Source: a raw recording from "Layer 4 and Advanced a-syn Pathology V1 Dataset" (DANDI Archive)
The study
Alpha-synuclein preformed fibrils (PFFs), which seed Lewy-like aggregates, were injected into mouse primary visual cortex (V1). Neuronal calcium was then imaged in vivo, in layer 4 at 3-6 months and in other mice at an advanced stage.

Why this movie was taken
It is one of many recordings collected to follow V1 activity after injection, and was not chosen for what it shows. It films V1 of live Scnn1a-Cre:GCaMP8s mouse 1152 at 6 months; the file does not say whether this mouse got fibrils or was a control. The run is labelled DG, read as drifting gratings; stimulus times are not stored. Two-photon imaging shows GCaMP8s, mainly in layer 4 excitatory neurons; it brightens when they fire and does not label aggregates. Left: fluorescence, fixed contrast. Right: same field, dF/F above each pixel's 30th percentile in this clip, 0% (black) to +86% (white); fine speckle is noise, embossed edges are tissue motion. The clip is an excerpt (raw frames 412-1011 of 1500, 10 Hz), four averaged per frame: 150 frames, 0.4 s apart, 0 to 59.6 s, so fast events are blurred. Frames were rigidly aligned, smoothed and downsized. No spatial scale; orientation may be rotated or mirrored.

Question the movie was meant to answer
Which cells in this V1 field change in calcium signal during a visual stimulation run, when, how strongly, and how far together?

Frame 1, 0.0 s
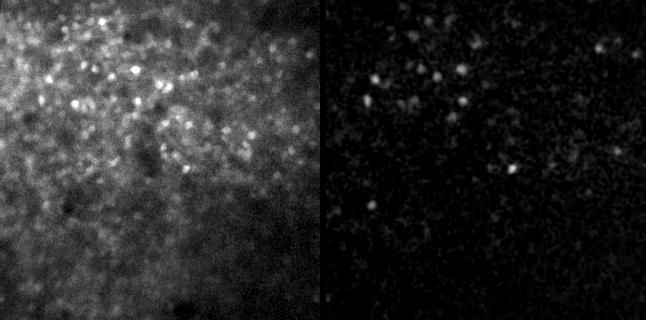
Layer 4 excitatory neurons of mouse V1 are the main cortical target of visual thalamus; they combine that input with dense local recurrent excitation and inhibition and pass it on, largely to layer 2/3. Each spike opens voltage-gated calcium channels, and GCaMP8s in these Scnn1a-Cre cells brightens as calcium enters, then fades over some hundreds of milliseconds as calcium is cleared, so sustained brightness implies repeated firing. In mouse V1, cells preferring different grating orientations are intermixed, so a drifting grating should recruit a scattered subset rather than a patch. The run asks which cells respond, and how far together, in a cortex that may or may not carry fibril-seeded alpha-synuclein; aggregates are invisible here.

At the start, the network is sparsely active. Small somata crowd one half of the field in a hazy glow of neuropil and out-of-focus cells, while the dark gaps are probably blood vessels. Only some fifteen to twenty cells stand clearly above their own baseline, most of them dispersed through the densest region, with quiet neighbours between them. Several bright resting somata show little change, so brightness alone, which also reflects indicator level, does not mean firing. One frame cannot separate a grating response from spontaneous activity.

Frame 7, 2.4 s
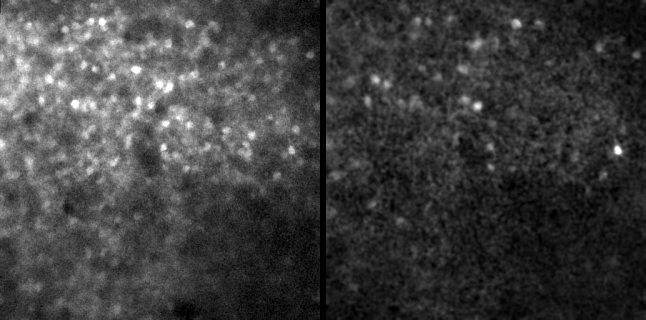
The active set of layer 4 cells turns over within about two seconds, without the network firing as one. Several cells active at the start lose calcium signal gradually, including the isolated one below the central dark gap, which has lost more than half of its rise by 1.6 s and most of it by 2.0 s. That is slower than GCaMP8s fades after a visual response in V1 (median half-decay about 0.14 s; PMC10060165), so firing probably tapered instead of stopping at once. Others join at different times: a cell just above that gap appears at 1.2 s and strengthens, one near the field's edge follows at about 1.6 s, and a far lateral cell surges from 2.0 s to become the strongest at 2.4 s. A close pair in the dense region stays elevated, suggesting continued firing.

Staggered onsets among distant cells argue against one shared trigger, though differing tuning or response delays could produce them. The haze between somata also rises at 1.2 s, dips, then rises again by 2.4 s. Shared neuropil input is possible, but slight focal movement could do the same.

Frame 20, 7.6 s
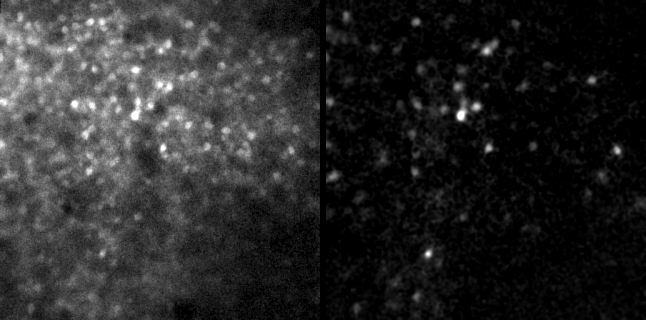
A small, dispersed group of layer 4 cells settles into sustained activity, while other cells drop out. Next to the already active cell above the central gap, a neighbour rises faintly at 3.2 s, strongly by 4.0 s, and remains the brightest of the cluster through 7.6 s. The far lateral cell also holds its signal for over five seconds, far longer than one GCaMP8s decay, so both are probably firing repeatedly. A close pair farther above the cluster surges by 4.4 s and stays strong to 7.6 s. A cell beside the gap, faint since about 1 s, stands out by 4.8 s, as does one in the sparse half, which strengthens further at 6.4 s. Elsewhere, a cell near the field's edge is strong from 4.8 to 6.0 s and then fades, like a burst lasting a second or two, and the dense-region pair declines after 2.4 s.

This overlapping but unsynchronised activity would fit a shared drive to similarly tuned cells, or recurrent support; stimulus times are needed to decide. Haze swells around 4.0 s, more over the dense region than in cell-poor tissue, so it is probably neuropil activity. The abrupt field-wide dimming at 7.6 s reaches cell-poor tissue without any sideways tissue shift. A focus change could do this, but so could a shared loss of input, since V1 neuropil can vary coherently over wide areas (layer 2/3; PMC5519560).

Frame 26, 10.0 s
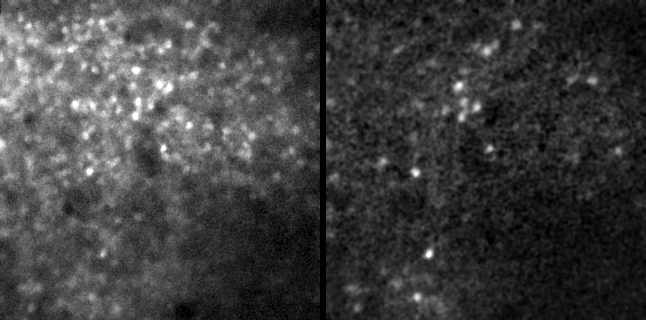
The active layer 4 group changes membership again: a dominant cell winds down while others take over. The brightest neuron above the central gap holds its signal to 8.4 s, then falls to its neighbours' level by 9.2 s, even as the surrounding haze recovers. That points to a real drop in firing, with calcium falling over roughly a second. The far lateral cell also fades. By contrast, a dense-region cell that was nearly quiet reappears at 9.6 s and is among the strongest at 10.0 s, joined by a fainter neighbour and by a stronger cell higher in the central cluster. One sparse-half cell stays high throughout, so it is probably still firing, and another there strengthens from 9.2 s.

Several onsets near 9.6 to 10.0 s could reflect a new grating or a spontaneous upswing. The haze, lowest at 8.8 s, rises by a similar fraction in cell-rich and cell-poor tissue by 10.0 s, as the tissue shifts slightly. An animal's movement could both displace the tissue and raise neuropil activity, so the haze does not separate the two.

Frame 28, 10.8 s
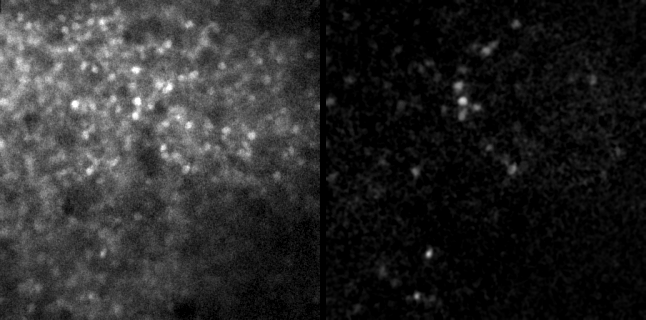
Activity in the central cluster of layer 4 cells passes between close neighbours rather than rising and falling together. The middle cell, a different neuron from the one beneath it that led until 8.4 s, is modest at 10.0 s, climbs by 10.4 s and leads the cluster at 10.8 s, so renewed firing is likely. The former leader keeps weakening, and the cell above the middle one stays strong to 10.4 s and then declines. The dense-region cell that reappeared at 9.6 s also drops by 10.8 s, consistent with a short burst followed by calcium clearance. On the far side of the gap, the isolated cell that faded in the first two seconds returns at 10.4 s and is clear by 10.8 s, while the sparse-half cell weakens but persists.

The haze falls across the whole field by 10.8 s, including cell-poor tissue. Shared neuropil input may have ebbed or focus may have changed, and either could exaggerate the declines; the middle cell and the returning cell stand out against it and are more secure. Such different time courses argue against one shared on-off signal, though mixed tuning within a stimulus remains possible.

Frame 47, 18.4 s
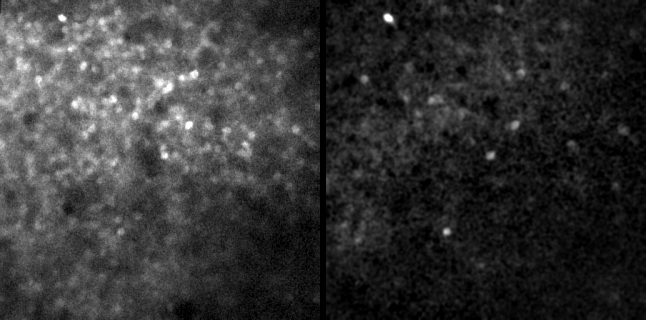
Layer 4 passes through a quiet spell and then recruits a different set of cells. The central cluster fades together from 12.0 s, is barely detectable at 14.4 s and gone by 16.0 s. This is slower than a single GCaMP8s decay, so firing probably tapered, and the shared decline suggests common drive was withdrawn despite the earlier uneven onsets. The sparse-half cell fades too, while the cell across the gap and a neighbour stay active to 12.0 s, then drop.

Against this lull, one cell near the field's edge surges at 15.6 s and remains strong at 18.4 s, probably firing repeatedly. Its solitary rise argues against field-wide dimming as the whole explanation. By 18.4 s, scattered cells join it, including one beside the gap and a different sparse-half cell, both faint at 17.2 s, while the old cluster's cells stay low. Haze rises by about the same fraction in cell-rich and cell-poor tissue, and the tissue shifts slightly at 18.0 s, so movement and neuropil input cannot be told apart. A new grating or spontaneous upswing could explain the switch.

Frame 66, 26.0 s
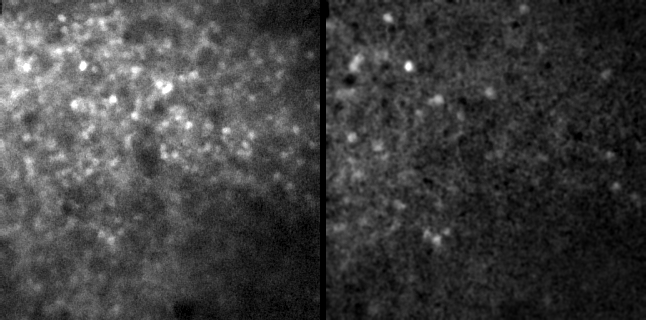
Layer 4 activity is handed from cell to cell, with overlapping but different durations. Two nearby dense-region neurons, faint or quiet at 18.4 s, surge together by 18.8 s. The one nearer the central gap is the neuron that led the central cluster from 4.0 to 8.4 s, so the same cell has been recruited again. It has dropped markedly by 20.8 s, like a short bout of firing, while its partner declines over several seconds with a close neighbour still active beside it, suggesting continued but weakening firing. The field-edge cell holds to 20.8 s and then fades. Another dense-region neuron, weak at 20.8 to 22.4 s, becomes the strongest by 23.6 s and remains so at 26.0 s, so it is probably firing repeatedly.

The shared surge at 18.8 s could reflect common input, but the divergent decays suggest different tuning, adaptation or inhibition.

The haze and cluster of spots in the sparse half at 26.0 s are poor evidence for recruitment: the tissue shifts sideways from 25.2 s, the brightening reaches cell-poor tissue and paired bright-dark edges appear, so brain movement probably moved other cells into view.

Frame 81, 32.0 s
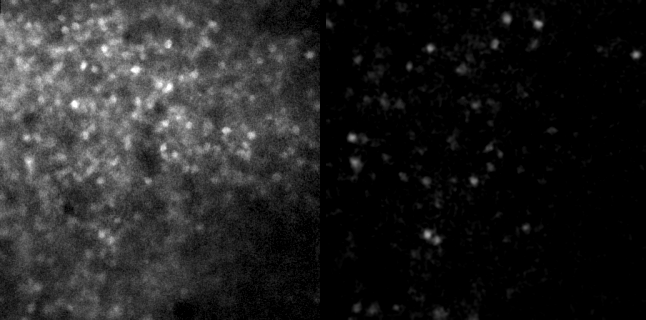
A new, widely spaced group of layer 4 cells takes over, each with its own duration. By 27.2 s, while the dominant dense-region neuron still fires, a cell across the central gap and an elongated spot, probably two touching somata, surge along the lower margin of the dense region. The neuron is much weaker by 28.8 s, and the gap cell by 30.0 s, fitting firing that ebbed after a few seconds. More margin cells join from 27.2 to 30.0 s, but the gap cell was early and non-adjacent, so this is not a simple travelling wave; shared input with different delays is one guess. A lateral cell peaks near 28.8 to 30.0 s, and several distant cells step up together at 30.4 s.

The tissue shifts slightly until about 29.2 s, so the weakest rises before then are uncertain. The sparse-half spots return at 28.0 s and persist through 32.0 s, after the shift has passed, so at least one is probably active. The field-wide dimming at 32.0 s could be a focus change or a shared loss of neuropil input, yet the late cells survive it.

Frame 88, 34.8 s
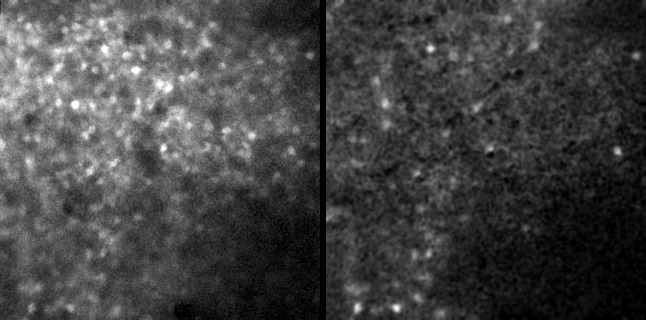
Layer 4 replaces one scattered active group with another, and the two overlap briefly. The two neurons at the dense region's outer edge and the pair in the sparse half lose about half their signal by 32.8 s. One edge neuron partly recovers with the field at 33.2 s, but the other and the sparse pair do not, so for these the dimming alone cannot explain the loss; firing probably ebbed.

Meanwhile, the far lateral neuron active in the first ten seconds appears faintly at 33.6 s and strengthens to 34.8 s. The cell beside the gap and two sparse-half cells that were active at 5 to 10 s return at about the same time, so part of an earlier group is recruited again. Sparse-half neurons near the field's edge also rise strongly by 33.6 s and stay high, so they are probably firing repeatedly. One dense-region neuron, weak at 34.0 s, surges again by 34.4 s, suggesting a renewed burst. Three nearby neurons emerge unevenly between 33.6 and 34.8 s, as local input or recurrent excitation might produce.

Neuropil may contribute to the recovered haze, but by 34.8 s dark streaks and paired edges, including at the cell beside the gap, indicate tissue movement, making the weakest rises uncertain.

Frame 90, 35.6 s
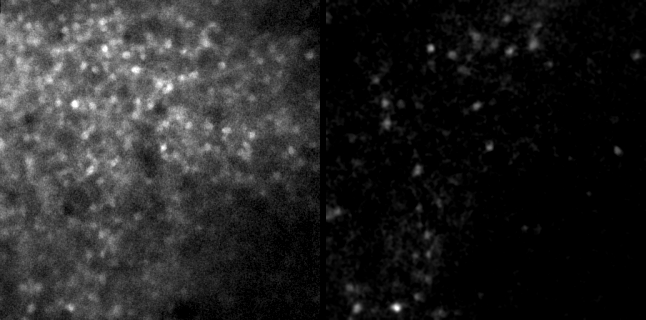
Layer 4 keeps much of its active group while a few cells are briefly reinforced, so this looks more like partial turnover than a network shutdown. A neuron above the central gap and one at the dense region's lower margin, beside the now quiet touching pair, strengthen at 35.2 s and are weaker but distinct at 35.6 s, suggesting a short bout of renewed firing. Both were also active around 10 s. Toward the field's edge, one dense-region neuron becomes distinct by 35.2 s and holds, alongside neighbours that were already active. The brightest sparse-half cell also persists, probably through repeated firing, whereas the far lateral neuron weakens. Among the three nearby neurons, the upper two dim while the third gains by 35.2 s, which argues against purely shared input.

The haze collapses within 0.4 s, even in cell-poor tissue and without a sideways tissue shift. A focus change or a shared loss of neuropil input could do this, and either may exaggerate the cellular declines. The cell beside the gap remains compact once its dark edge disappears, so it is probably truly active.

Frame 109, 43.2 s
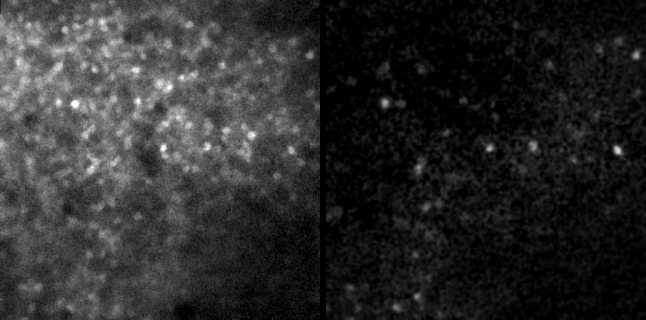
Layer 4 drops most of its earlier active group, but a few widely separated neurons keep or regain their signal. The dense-region neuron that was strong at 35.6 s peaks near 36.4 s and fades to almost nothing by 40.8 s, and the brightest sparse-half cell weakens over a similar period, both fitting firing that ebbed. The cell beside the gap instead strengthens through 38.0 to 39.2 s, dips at 40.8 s and recovers by 41.6 s. The far lateral neuron, last seen weakening, fluctuates and then surges from 41.2 s, in step with that recovery. Both are probably firing in repeated bouts. The middle cell of the old central cluster also returns from about 38.4 s and fades by 43.2 s.

By 43.2 s one of the three nearby neurons has regained strength without its lower neighbour, and cells beyond the gap and near the field's edge have joined. Similar tuning could unite these distant cells, but so could chance spontaneous overlap.

The haze at 39.2 s comes with dark patches beside cells and follows a small tissue shift at 38.4 to 38.8 s, so movement probably contributes; the later haze spans cell-rich and cell-poor tissue and cannot be assigned to either cause.

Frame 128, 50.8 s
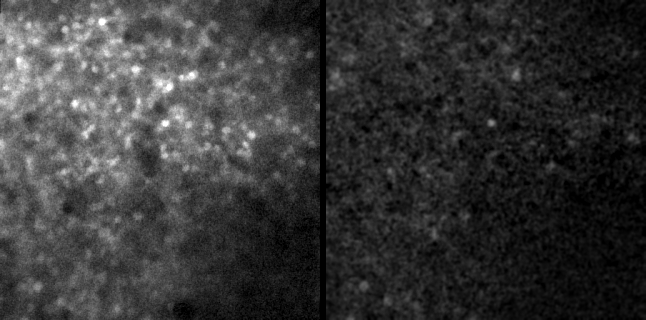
Layer 4 recruits a few new neurons while most of the previous group falls silent. The cell beside the gap and its partner across it decline at 44.0 to 44.8 s; the first had been elevated for about ten seconds, so sustained firing ended. The far lateral neuron declines more slowly and is nearly lost by 47.2 s, so its firing probably tapered. At 44.0 s a neuron at the dense region's lower margin and a weaker lateral neighbour switch on together. The neighbour fades within about two seconds, but the margin neuron surges again at 46.4 s and stays elevated to about 49.6 s, too long for one calcium transient. Another neuron, just above the gap, is strong by 47.2 s and still visible at 50.8 s, probably firing repeatedly but less. From 48.8 s a field-edge soma is weakly active.

The wider recruitment at 47.2 s could reflect a new grating or a spontaneous upswing, but haze rises with it as the tissue shifts slightly. By 48.0 s that haze vanishes even from cell-poor tissue, without a sideways shift, so either focus or shared neuropil input changed. The few somata surviving it, including the margin neuron and the one above the gap, are the most secure responders. The returning haze at 50.8 s leaves the other late, faint rises uncertain.

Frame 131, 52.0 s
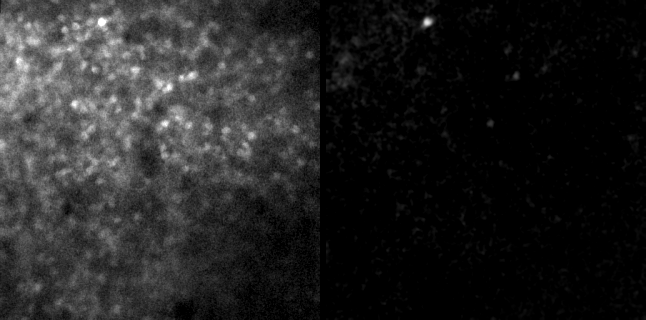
Layer 4 activity narrows to one strongly active neuron while most of the weaker signals disappear. A soma near the field's edge in the dense region, bright at rest and only weakly active at 50.8 s, surges by 51.2 s and stays high through 52.0 s. The fast onset fits a burst of spikes, and the lack of clear decay over 0.8 s suggests that firing continued. Its neighbours hardly follow, so this looks like selective drive or spontaneous firing rather than local synchrony. It also shows that a bright resting soma can still respond.

The neuron just above the gap keeps fading slowly, and another farther above weakens after 51.2 s but remains detectable. A few dense-region cells rise faintly at 51.2 s and are nearly lost by 52.0 s, perhaps after brief, weak firing. The haze falls even in cell-poor tissue, so a focus change or shared loss of neuropil input may exaggerate these declines, but neither can explain the surge.

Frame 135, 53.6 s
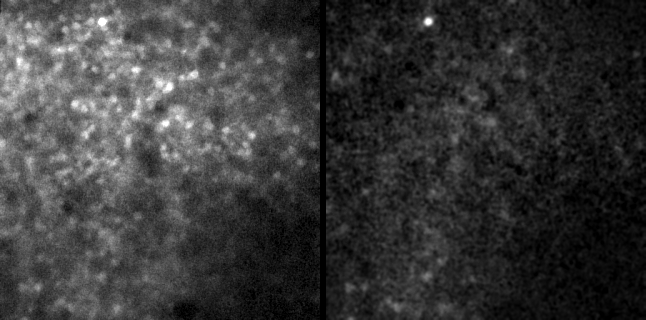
One layer 4 neuron keeps firing while the cells around it stay nearly silent. The soma near the field's edge that surged at 51.2 s remains strong through 53.6 s. That is about 2.4 s, longer than one GCaMP8s transient should last, so calcium entry must be renewed by repeated spiking. Its neighbours still do not join, which favours a selectively tuned or spontaneously active cell over local synchrony.

The neuron just above the gap edges up by 52.4 to 52.8 s and holds at 53.2 s, fitting weak continued firing. The cell farther above it instead drops out by 53.2 s, so its firing probably stopped. Two faint somata near the gap at 52.8 s are too brief and weak to count as responses.

At 53.6 s the haze jumps within one frame, equally in cell-rich and cell-poor tissue, with dark spots at some dense-region somata and a slight tissue shift. No broad recruitment of somata accompanies it. Movement probably contributes, although shared neuropil input could too, and the faint sparse-half spots remain unconfirmed.

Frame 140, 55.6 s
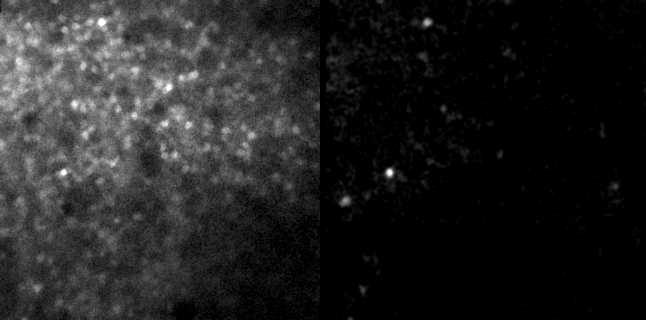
Layer 4 goes through a brief, more widely shared activation that leaves two neurons active while the earlier dominant cell winds down. At 54.0 s the haze rises further and looks strongest in a band across the dense region, but cell-poor tissue rises almost as much in proportion (about 20% against 23%). Shared neuropil input is plausible, and movement may contribute. A soma above the central gap stands out in that frame, and by 54.4 s several others are distinct along the band. Most fade by 55.2 s, as after short bursts.

The neuron at the dense region's lower margin appears at 54.4 s, strengthens to about 55.2 s and stays high, with a weaker lateral neighbour following a similar course. The same two cells had switched on together at 44.0 s, so this is a repeat of an earlier pairing. Repeated spiking probably sustains the margin cell now, and similar tuning or recurrent support may link the two.

The field-edge soma weakens from 54.8 s, consistent with ebbing firing. The abrupt haze loss at 55.6 s reaches cell-poor tissue, so a focus change or fall in shared input may exaggerate its last drop.

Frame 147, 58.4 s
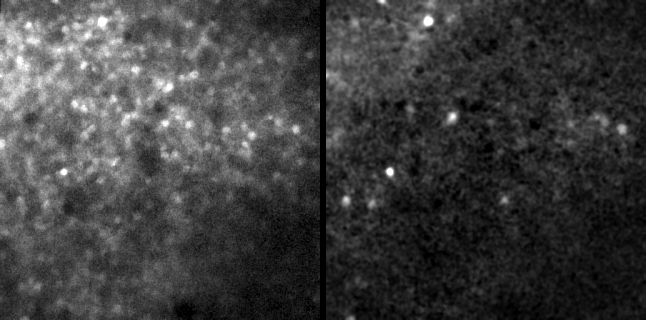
Layer 4 builds a sparse, widely spaced active group around a neuron that keeps firing. The neuron at the dense region's lower margin stays strong from 55.6 to 58.4 s, about four seconds since it appeared, and its weaker lateral neighbour also persists, so repeated spiking probably renews their calcium. A cell above the central gap rises clearly at 56.8 s and is strong by 57.6 s. By then a far lateral neuron, a different one from that active earlier, has surged and a sparse-half cell has emerged more weakly. The lateral signal falls to about half by 58.0 s, like a short burst, while the gap-side cell holds.

The field-edge soma was not finished: it lingers weakly, then is strong again by 57.2 s, suggesting renewed firing. These rises remain after the haze over the dense region subsides at 57.6 s, so they are secure. Their near coincidence could reflect shared stimulus drive or a spontaneous upswing.

The haze at 58.4 s looks strongest over one dense corner but rises equally in cell-poor tissue as the tissue shifts sideways, so movement probably adds to any neuropil input.

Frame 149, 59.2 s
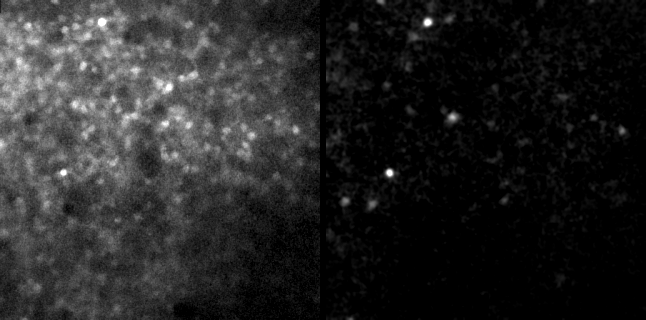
Layer 4 keeps a small core of neurons firing while the weaker members of the group wind down. The neuron at the dense region's lower margin stays strong, now nearly five seconds after it appeared, and the field-edge soma is also undiminished, so repeated spiking probably still renews calcium in both. The cell above the central gap dims but remains clear. The far lateral neuron holds at about half its peak against its surroundings, which suggests weak continued firing, while the sparse-half cell weakens further by 59.2 s, fitting firing that ebbed. Of two weaker cells near the lower-margin neuron, one declines while the other holds.

The haze drops in two steps, even in cell-poor tissue and without a sideways shift, so a focus change or falling neuropil input may exaggerate these fades; it makes the surviving cells more secure.

Near the end of the clip, activity remains confined to small, scattered, changing groups, with no field-wide synchronous burst of somata seen. Without stimulus times or injection status, neither grating tuning nor pathology can be read from this.

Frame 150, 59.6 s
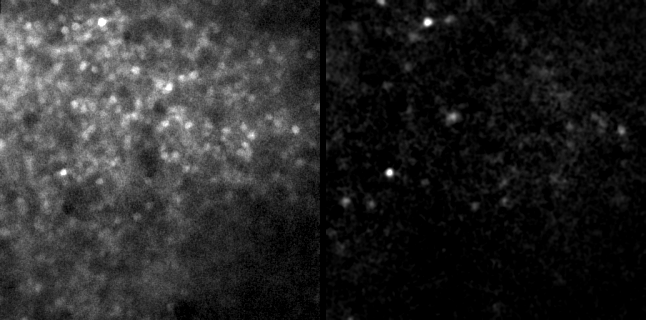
Layer 4 ends the clip much as it was 0.4 s earlier, with two neurons still strongly active while a weaker one continues to wind down. The neuron at the dense region's lower margin and the field-edge soma show no clear decay, so spiking probably still renews their calcium. The cell above the central gap dims again, as does the weaker of the two cells near the lower-margin neuron. Both declines fit calcium clearance after firing ebbed, and because the background does not fall this time, a field-wide dimming does not explain them. The far lateral neuron is faint but has not gone.

A slight, diffuse rise on the lateral side resolves into no clear new soma. It could be weak neuropil input or a small focus change, and it is too close to frame-to-frame flicker to count as recruitment. The two strong cells are still active at the cut, so their full response durations are unknown.

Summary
Layer 4 excitatory neurons combine thalamic input with local recurrent excitation and inhibition. When they spike, calcium enters and GCaMP8s brightens, then fades as calcium is cleared. Throughout this minute the network stayed sparsely active, and membership of the active group kept changing. About fifteen to twenty scattered cells were active at 0 s. A cluster above the central gap then dominated, with its members trading strength through 10.8 s before fading together by 16.0 s. A field-edge cell bridged the lull, and dense-region neurons took over from 18.8 to 26.0 s, including the cluster's former leader. Widely spaced cells followed from 27.2 s. At 33.6 s sparse-half cells became prominent and part of the first group returned, with a far lateral neuron lasting to about 46 s. From 44.0 s a lower-margin neuron and a few others carried activity to 50.8 s. Another field-edge soma surged at 51.2 s, weakened, then recovered by 57.2 s. The lower-margin neuron returned at 54.4 s, and both were still active at 59.6 s. Multi-second signals probably reflect repeated spiking.

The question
Partly. The movie shows which cells changed and when: scattered small groups, mostly in the dense region, with some in the sparse half (0.0, 10.8, 35.6, 59.6 s). The strongest cells reached the +86% display ceiling, so their peaks are underestimated; many others rose weakly. Durations ranged from under a second or two to about twelve. Neurons far apart were sometimes active together (27.2 s, 57.6 s), but usually with staggered onsets, and no field-wide synchronous burst of somata appeared. Rises in the field-wide haze often came with small sideways tissue shifts (10.0, 58.4 s), whereas its falls did not (7.6, 35.6 s), so movement, focus and shared neuropil activity cannot be fully separated. Without stimulus times, visual responses cannot be separated from spontaneous firing: a spontaneous-activity run from the same mouse a month earlier shows similarly abrupt group switches and multi-second signals. Without injection status, nothing follows about pathology.

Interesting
1. Some neurons were active for long periods and more than once: the far lateral neuron was active at 2 to 10 s and again for about twelve seconds from 33.6 s, and the lower-margin neuron switched on with the same lateral neighbour at 44.0 and 54.4 s. Repeated spiking is likely; a recurring stimulus, a recurring spontaneous assembly or chance could bring cells back. Stimulus-aligned repeats would test for grating drive, and targeted electrical recording would separate spiking from slow calcium clearance.

2. Close neighbours in the central cluster traded strength (8.4 to 10.8 s), then faded together (12.0 to 16.0 s). Shared input shaped by different tuning, adaptation or inhibition could do this. The sequence is fairly secure, the mechanism uncertain. Single-cell tuning, neuropil-corrected correlations and holographic stimulation of one member would test it.

3. Resting brightness did not predict responsiveness: the lower-margin neuron was inconspicuous at 0.0 s but strong at 59.6 s, whereas the field-edge soma active from 51.2 s was bright at rest and also responded. Indicator level, depth or resting calcium could differ. I am confident in the contrast, not its cause. A co-expressed static marker, depth stacks and post hoc phospho-alpha-synuclein staining of the same cells would separate expression, focus and aggregate burden.

